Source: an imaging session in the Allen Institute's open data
# Parvalbumin cells of mouse visual cortex at both ends of arousal

Roughly a quarter of the parvalbumin (PV) interneurons in this recording, most of them in one higher visual area, were active in two opposite states: when the mouse ran, and when it sat motionless with a tiny pupil, apparently drowsing. In ordinary quiet waking they were at their quietest. Other PV cells favoured only one end of that range. A cell's preference largely lasted the hour, and it said more about which cells it fluctuated with than its cortical area did.

The visual responses held a second surprise. The experiment was built around coherent motion, yet PV cells in primary visual cortex responded about 40% less when all the dots on the screen moved together than when the dots moved in disorder.

## The cells and the experiment

PV cells are fast-spiking inhibitory neurons that contact the cell bodies of nearby pyramidal cells. They collect excitation from many neighbours and are broadly tuned, although nearby PV cells can differ in what they prefer (Znamenskiy and colleagues, 2024). They are often pictured as one pool that returns inhibition in proportion to local activity.

Here PV cells of an adult male mouse expressed the calcium indicator GCaMP6s. Four areas were imaged together for 63 minutes, each at two depths between about 160 and 260 µm, in layer 2/3. There were 77 distinct cells with clear signals: 11 in primary visual cortex (V1), and 17, 20 and 29 in the lateromedial (LM), anterolateral (AL) and rostrolateral (RL) areas. Activity is given as a change in a cell's brightness, a slow stand-in for its firing.

The mouse was head-fixed on a wheel, with no recorded task, and moved 16% of the time. Apart from one long active stretch, it ran in brief, slow bouts of a few centimetres per second. It saw 1,989 one-second displays of bright dots on a dark screen. Dots filled the screen, or a small patch, or both, with the patch moving differently from its background. Successive blocks varied coherence (the fraction of dots moving the same way), density, speed and patch size. Twelve minutes of flickering spots ended the session. Visual responses below are measured against trials with only the patch, which left the screen nearly dark, so they include any response to the arrival of light.

## One class of cell, three relations to arousal

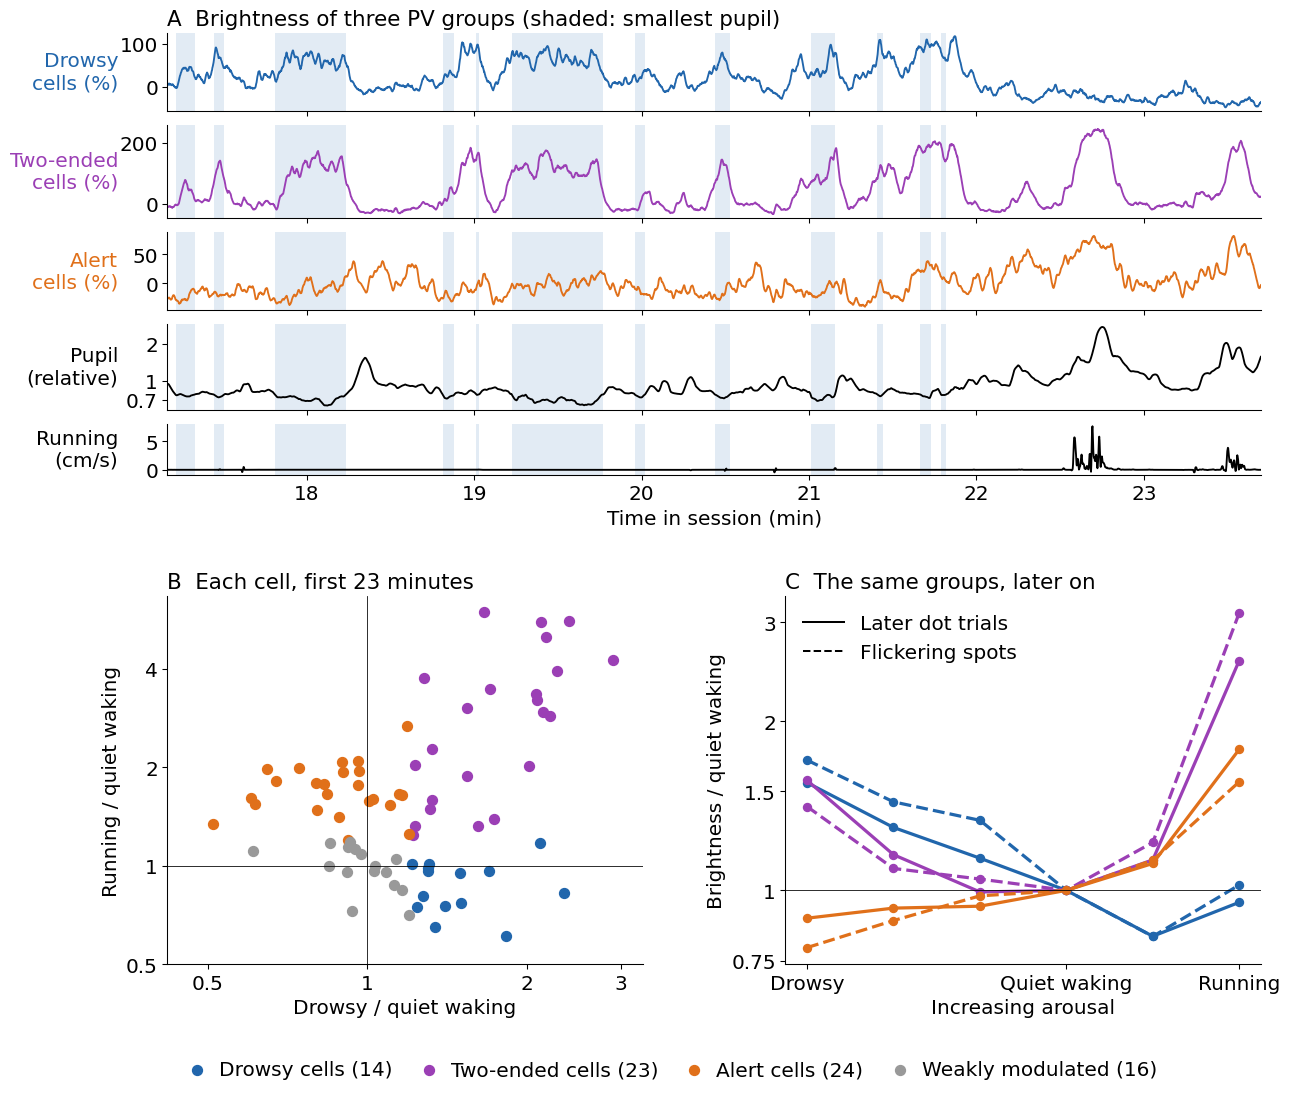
Running raised activity in 64 of the 77 cells and lowered it in two. That much agrees with earlier work in V1 (Pakan and colleagues, 2016). The cells parted ways when the mouse was still. Under the flickering spots, when the screen no longer switched between dark and bright, 36 grew more active as the pupil narrowed, and 26 as it widened.

I call the 15% of still time with the smallest pupil "drowsy", and still time with a middling to fairly wide pupil "quiet waking". In drowsy spells the pupil was 20–32% narrower than in quiet waking. Sustained spells typically lasted about 7 seconds, and the longest 33. Head-fixed mice often fall asleep during imaging (Turner and colleagues, 2020), but no brain waves were recorded here, so the name is an inference.

Asking which states brightened a cell by more than 20% during the first 23 minutes gives three groups (panels A and B). Fourteen **drowsy cells** rose only in drowsiness. Twenty-four **alert cells** rose only in running. Twenty-three **two-ended cells** rose in both. The other 16 changed less. The groups are regions of a continuum, with no clear gaps between them, and slightly different definitions give as few as 18 two-ended cells.

The cells largely kept these habits (panel C). In later dot trials, up to minute 37, the median two-ended cell was 1.6 times as bright in drowsiness as in quiet waking, and 2.6 times as bright in running. Drowsy cells reached 1.6 times in drowsiness and hardly changed with running. Alert cells dimmed slightly in drowsiness and reached 1.8 times in running. Of the 23 two-ended cells, 22 again rose at both ends. The mouse then stayed alert until the dots ended. Under the flickering spots, a quite different stimulus, 20 rose at both ends, although the drowsy rise was weaker (1.4 times) and only about half still cleared 20% at both.

The mix differed by place. Nine of the 11 V1 cells were alert cells, and no V1 cell was a drowsy cell. Fourteen of the 23 two-ended cells lay in RL. In all four areas the deeper cells leaned more towards a wide pupil than the shallower ones, a modest trend in small samples that was clear only under the spots.

Movement of the brain is a poor explanation, because the drowsy rises came with the wheel at rest and running mostly pushed cells in one direction, though small shifts of focus could not be measured. Light from surrounding tissue is another poor one. That tissue brightened by only 12–15% in drowsiness, and the cells' preferences were nearly identical whether or not its light was subtracted. The dots themselves narrowed the pupil, but nine cells in ten kept their group when this reflex was allowed for.

Other work supplies possible causes. In anaesthetised mice, stimulating the cholinergic basal forebrain excites some PV cells and suppresses others, through a muscarinic route and an indirect nicotinic one (Alitto and Dan, 2013). Inhibitory subtypes that favour rest express more inhibitory acetylcholine receptors (Bugeon and colleagues, 2022). PV calcium activity also climbs over the course of an episode of slow-wave sleep (Niethard and colleagues, 2021). My guess is that two separate drives reach these cells: synchronous cortical bursts at low arousal, and movement-related excitation at high arousal. Two-ended cells would receive both, and quiet waking would be the trough between them. Calcium cannot tell whether their two peaks reflect the same pattern of spikes.

## Distant cells can act together, and a few neighbours take turns

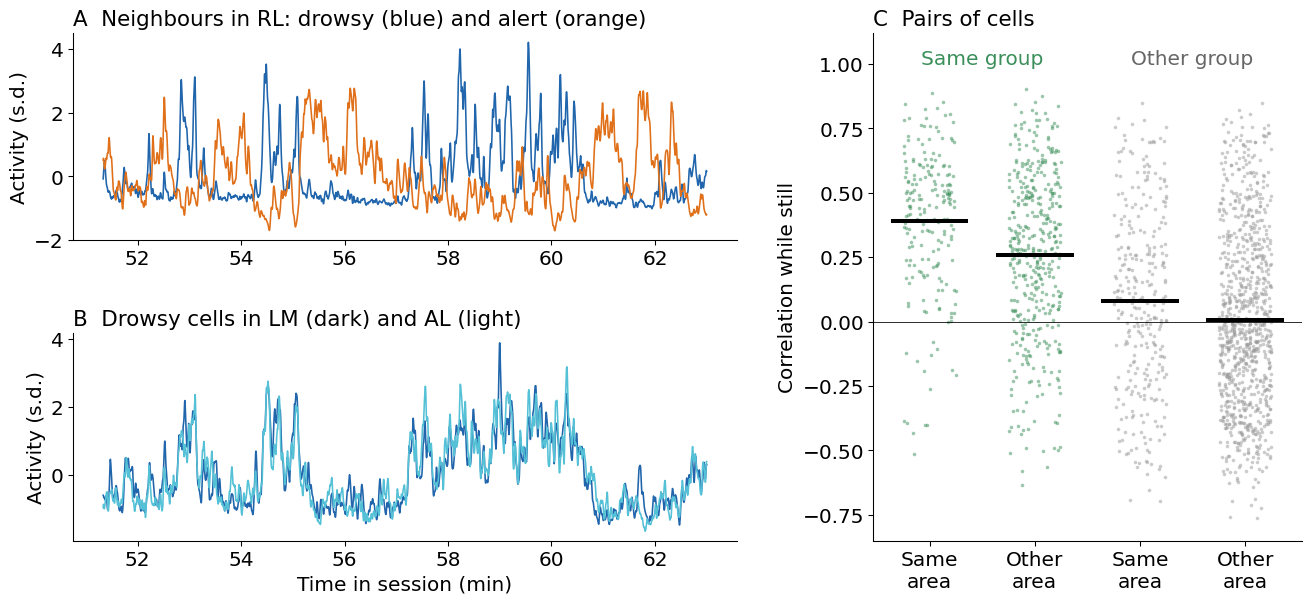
Two PV cells in RL, only 25 µm apart, were active in alternation, with a correlation of −0.56 while the mouse was still (panel A). A cell in LM and a cell in AL traced almost the same course, with a correlation of 0.90 (panel B). These are the extreme cases. Most neighbours rose and fell together: the 61 pairs within 100 µm at the same depth had a median correlation of 0.38, against 0.06 for cells in different areas, and only seven were clearly opposed.

Arousal preference nevertheless cut across the areas. During still periods in the last twelve minutes, half an hour after the period that defined the groups, cells of the same group in different areas had a mean correlation of 0.26. Cells of different groups in the same area reached only 0.08. Sharing both group and area gave 0.39, and sharing neither gave 0.01 (panel C). None of 1,000 random regroupings produced as strong a link across areas. Drowsy cells were the most tightly bound, at 0.57 between areas.

Much of this is the arousal that the pupil reports. With the pupil's contribution removed, the advantage of group over area nearly vanished (0.20 against 0.16). Drowsy cells in different areas still correlated at 0.35, so they probably follow some state that the pupil tracks imperfectly. The bond was also slow. For fluctuations faster than about two seconds, group membership made no clear difference across areas.

This pattern suggests a widely broadcast signal that each cell reads in its own way, and it needs no direct wiring between distant PV cells. It also means that a change of state alters which PV cells are most active in one small piece of cortex. Such changes were a large part of these cells' lives: running and pupil predicted a median 25% of the variation in their overall brightness from trial to trial, and did better than the stimulus in 66 of the 77. The quick rise or fall within a display, in most cells, followed the stimulus more closely.

## Orderly motion recruits less PV activity in V1

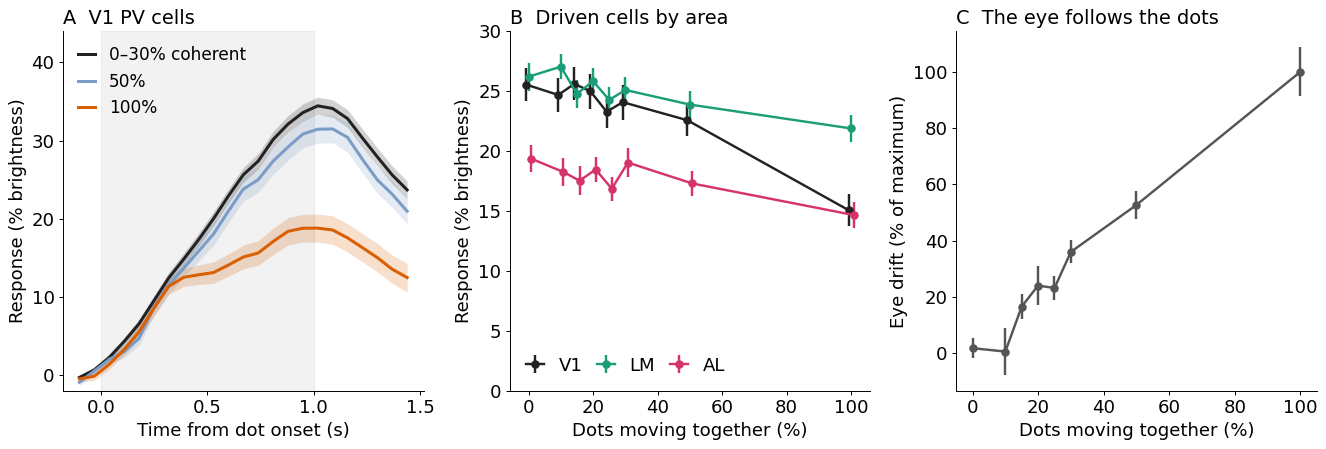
As coherence rose, 35 cells responded less and only four responded more. Shuffled trials never yielded more than five such cells in total. The effect was clearest in V1, where nine of 11 cells declined. V1 cells brightened by 25% on average at coherences of 0–30%, by 23% at half coherence, and by 15% at full coherence. That is a loss of 39%, most of it in the last step. Visually driven cells in LM lost 14% and those in AL 20% (panel B; bars and bands show standard errors).

The V1 loss was similar for all three directions shown, at 36–42%, and it remained when the mouse was still. Even at each cell's best direction, coherent dots gave a third less than disordered ones. The loss also came late. For the first 0.3 seconds, coherent and disordered dots raised V1 activity alike. From about 0.4 seconds the coherent response flattened while the other kept climbing (panel A).

The eye offers a rival explanation. It drifted with the dots, detectably from 15% coherence, and more as coherence rose (panel C). Such following slows the image on the retina, and could itself produce a late loss. In AL it may explain part of the effect: the loss was more than twice as large on trials with strong following as on trials with weak following, though that gap could be chance. In V1 the loss was 33% with weak following and 44% with strong, and for a given direction the response had no clear relation to how far the eye moved. Eye movement therefore seems insufficient for V1, though only a stabilised image could settle the matter.

A plausible mechanism is pooling. Disordered dots excite pyramidal cells of every preferred direction, and a PV cell collects from all of them. Coherent dots keep driving one subset, which may adapt or suppress its neighbours within a few hundred milliseconds. If the pooled input saturates, half the dots moving at random would be enough to keep the response nearly full. Disordered dots may also carry extra flicker, which this experiment cannot separate from the variety of directions.

Excitatory populations in mouse visual cortex have been reported to grow more active with coherence, especially where they represent the lower visual field (Sit and Goard, 2020). If that holds at this site, coherent motion would shift the balance from inhibition towards excitation. Their stimulus differed, and no pyramidal cells were recorded here, so this remains a conjecture.

## A few cells prefer coherence, but direction matters little

Two AL cells strongly broke the rule. One brightened by 19% to disordered dots and by 53% to coherent dots in its best direction. The other went from 7% to 42%. Neither gained much at half coherence, and both also responded well to coherent motion in the opposite direction. They signalled uniform motion more than its heading. Two LM cells also favoured coherence.

Weak direction preference was general. All 38 driven cells in V1, LM and AL had positive mean responses to all three directions. Eleven reliably distinguished the two opposite directions, but the median direction index was only 0.10, on a scale where 0 means equal responses and 1 means a response to one direction alone. This is the broad tuning expected of cells that pool many inputs, although any response to the light itself would also lower the index. The coherence-preferring cells suggest that a minority draw on a more particular set of partners.

## V1 cells care about density, AL cells about speed

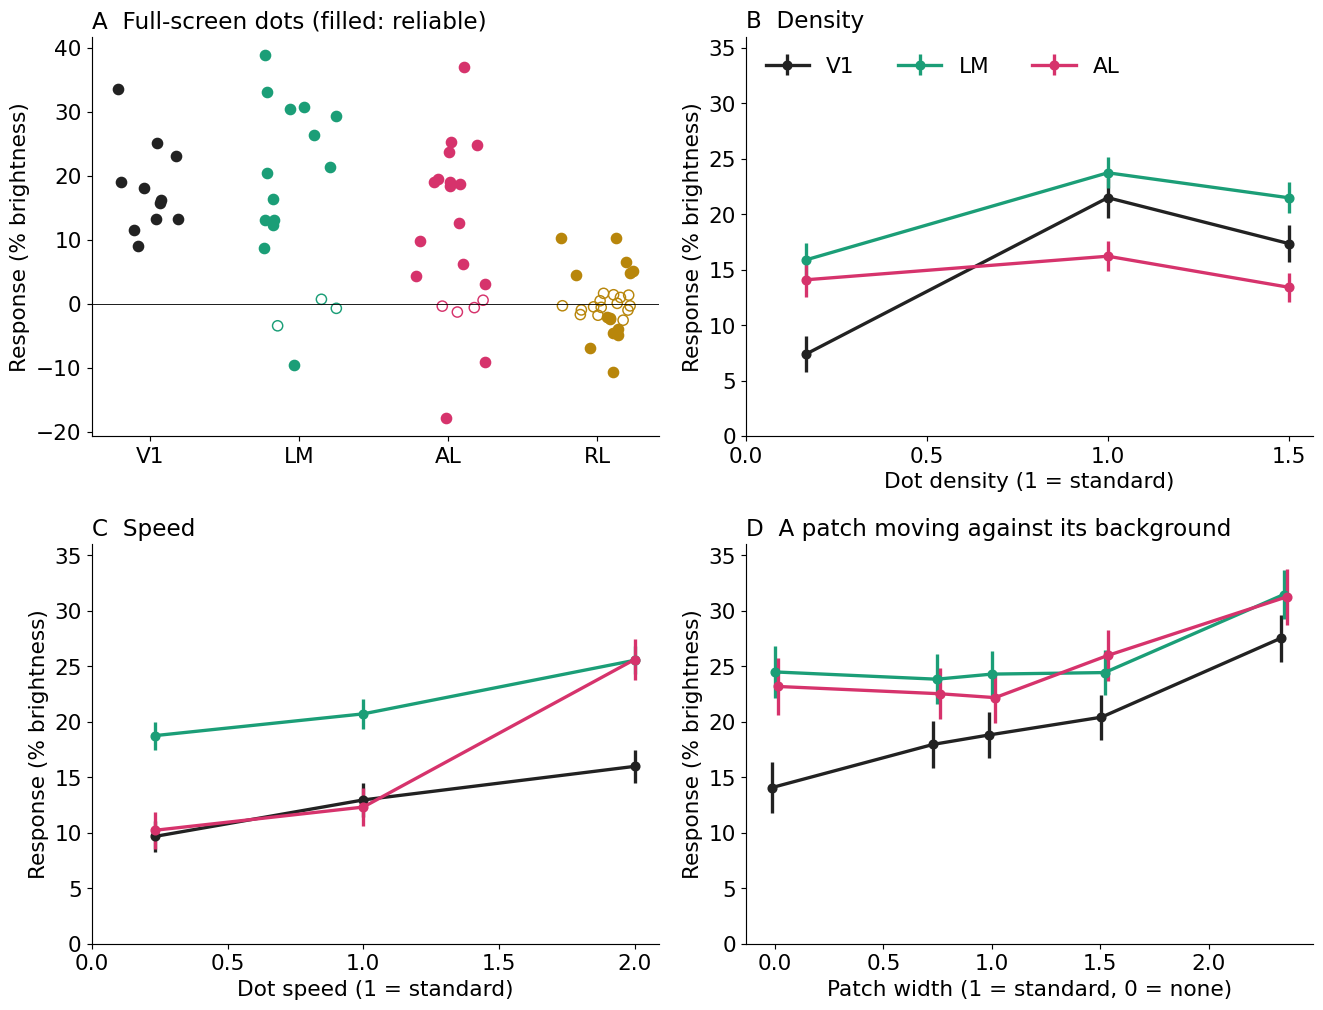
Full-screen dots excited all 11 V1 cells, 13 of 17 in LM and 14 of 20 in AL, with median responses of 16%, 21% and 19% among the excited cells (panel A). They suppressed one cell in LM and two in AL. Excited cells took from 0.1 to 0.6 seconds to reach half their peak, and each tended to keep its pace across separate sets of trials. Some jumped to a plateau, while others climbed throughout the display.

Thinning the dots to one sixth of the standard density, which also dimmed the display, cut the V1 response to 34% of its standard size. LM kept 67% and AL kept 87% (panel B). Packing the dots more densely than the standard added nothing in any of the three, which supports the idea of a saturating input. Speed reversed the order. Doubling it raised responses by 23% in V1 and in LM, but by 108% in AL (panel C). These comparisons hold within a block; between blocks, the V1 response to the same standard dots ranged from 13% to 21%.

PV cells probably inherit these traits from the excitatory cells around them. AL is generally known for large receptive fields and a liking for fast motion, and a large field would catch a dot even in a sparse display. Each area was sampled at one site, however, so position in the visual field could contribute to the differences.

## A large patch does what a full screen cannot

RL cells barely answered full-screen dots. Six of 29 were excited, eight were suppressed, and the median response was close to zero. Yet the RL population could be driven visually. The largest patch, 2.3 times the standard width and shown alone, brightened it by 10%, against 2% for a full screen in the same block (p = 0.002). This rests on 26 trials of that patch, and the gap was clear only while the mouse moved. LM and AL cells, on average, preferred the full screen.

Getting more from a smaller stimulus suggests surround suppression. But in 52 further trials the same patch still brightened RL cells by about 9% when surrounded by dots moving another way. Any suppression would have to be specific to shared motion, or the cells may instead respond to the patch's edge.

Set against a moving background, the standard patch changed no cell reliably in a comparison of 598 trials. The largest patch raised about a third of all cells above their response to the background alone and lowered almost none. In V1 it doubled the response, from 14% to 28% (panel D). This fits the coherence result, since two directions on the screen recruited more PV activity than one. The patch alone drove V1 cells by 16%, as much as the whole screen, so here too a uniformly moving surround may hold the response down.

It does not show that PV cells detect objects. The largest patch also added some light, and cells with a strong coherence effect were not especially sensitive to it. The receptive fields could not be mapped, so the smaller patches may simply have missed them.

## Darkness, and the cells that ignore the dots

The end of a display brought little rebound. Within half a second 58 cells were dimming and only a few were brightening. In the four dark pauses between blocks, each 10–12 seconds long, visually driven cells fell by a median 24–62%. The two pauses with no running before or during them gave falls of 24% and 38%. The stream of dots was thus holding these cells well above their level in the dark.

In the last pause the pupil more than doubled in width, yet the alert cells dimmed by a third. Darkness alone widens the pupil, so this need not have been a rise in arousal. The dimming more likely reflects lost visual drive, since 19 of the 24 alert cells were excited by full-screen dots.

Only six of the 23 two-ended cells were excited by those dots, partly because so many lay in RL. About one cell in ten, nearly all of them in RL, showed no reliable response to any dot display tested. They were far from silent: almost all followed running, and most were two-ended cells. Their best stimulus may never have been shown, or their main input may not be visual.

## What one mouse can show

This session shows that neighbouring PV cells can hold stable and opposite relations to arousal, that many peak at both of its extremes, and that a small sample of V1 PV cells prefers disordered to uniform motion. The proportions belong to one animal and to cells active enough to be seen. Whether the arousal groups are molecular subtypes, and whether they inhibit different pyramidal cells, is unknown. If they do have different targets, drifting from running through rest into drowsiness would move inhibition from one part of the local circuit to another.

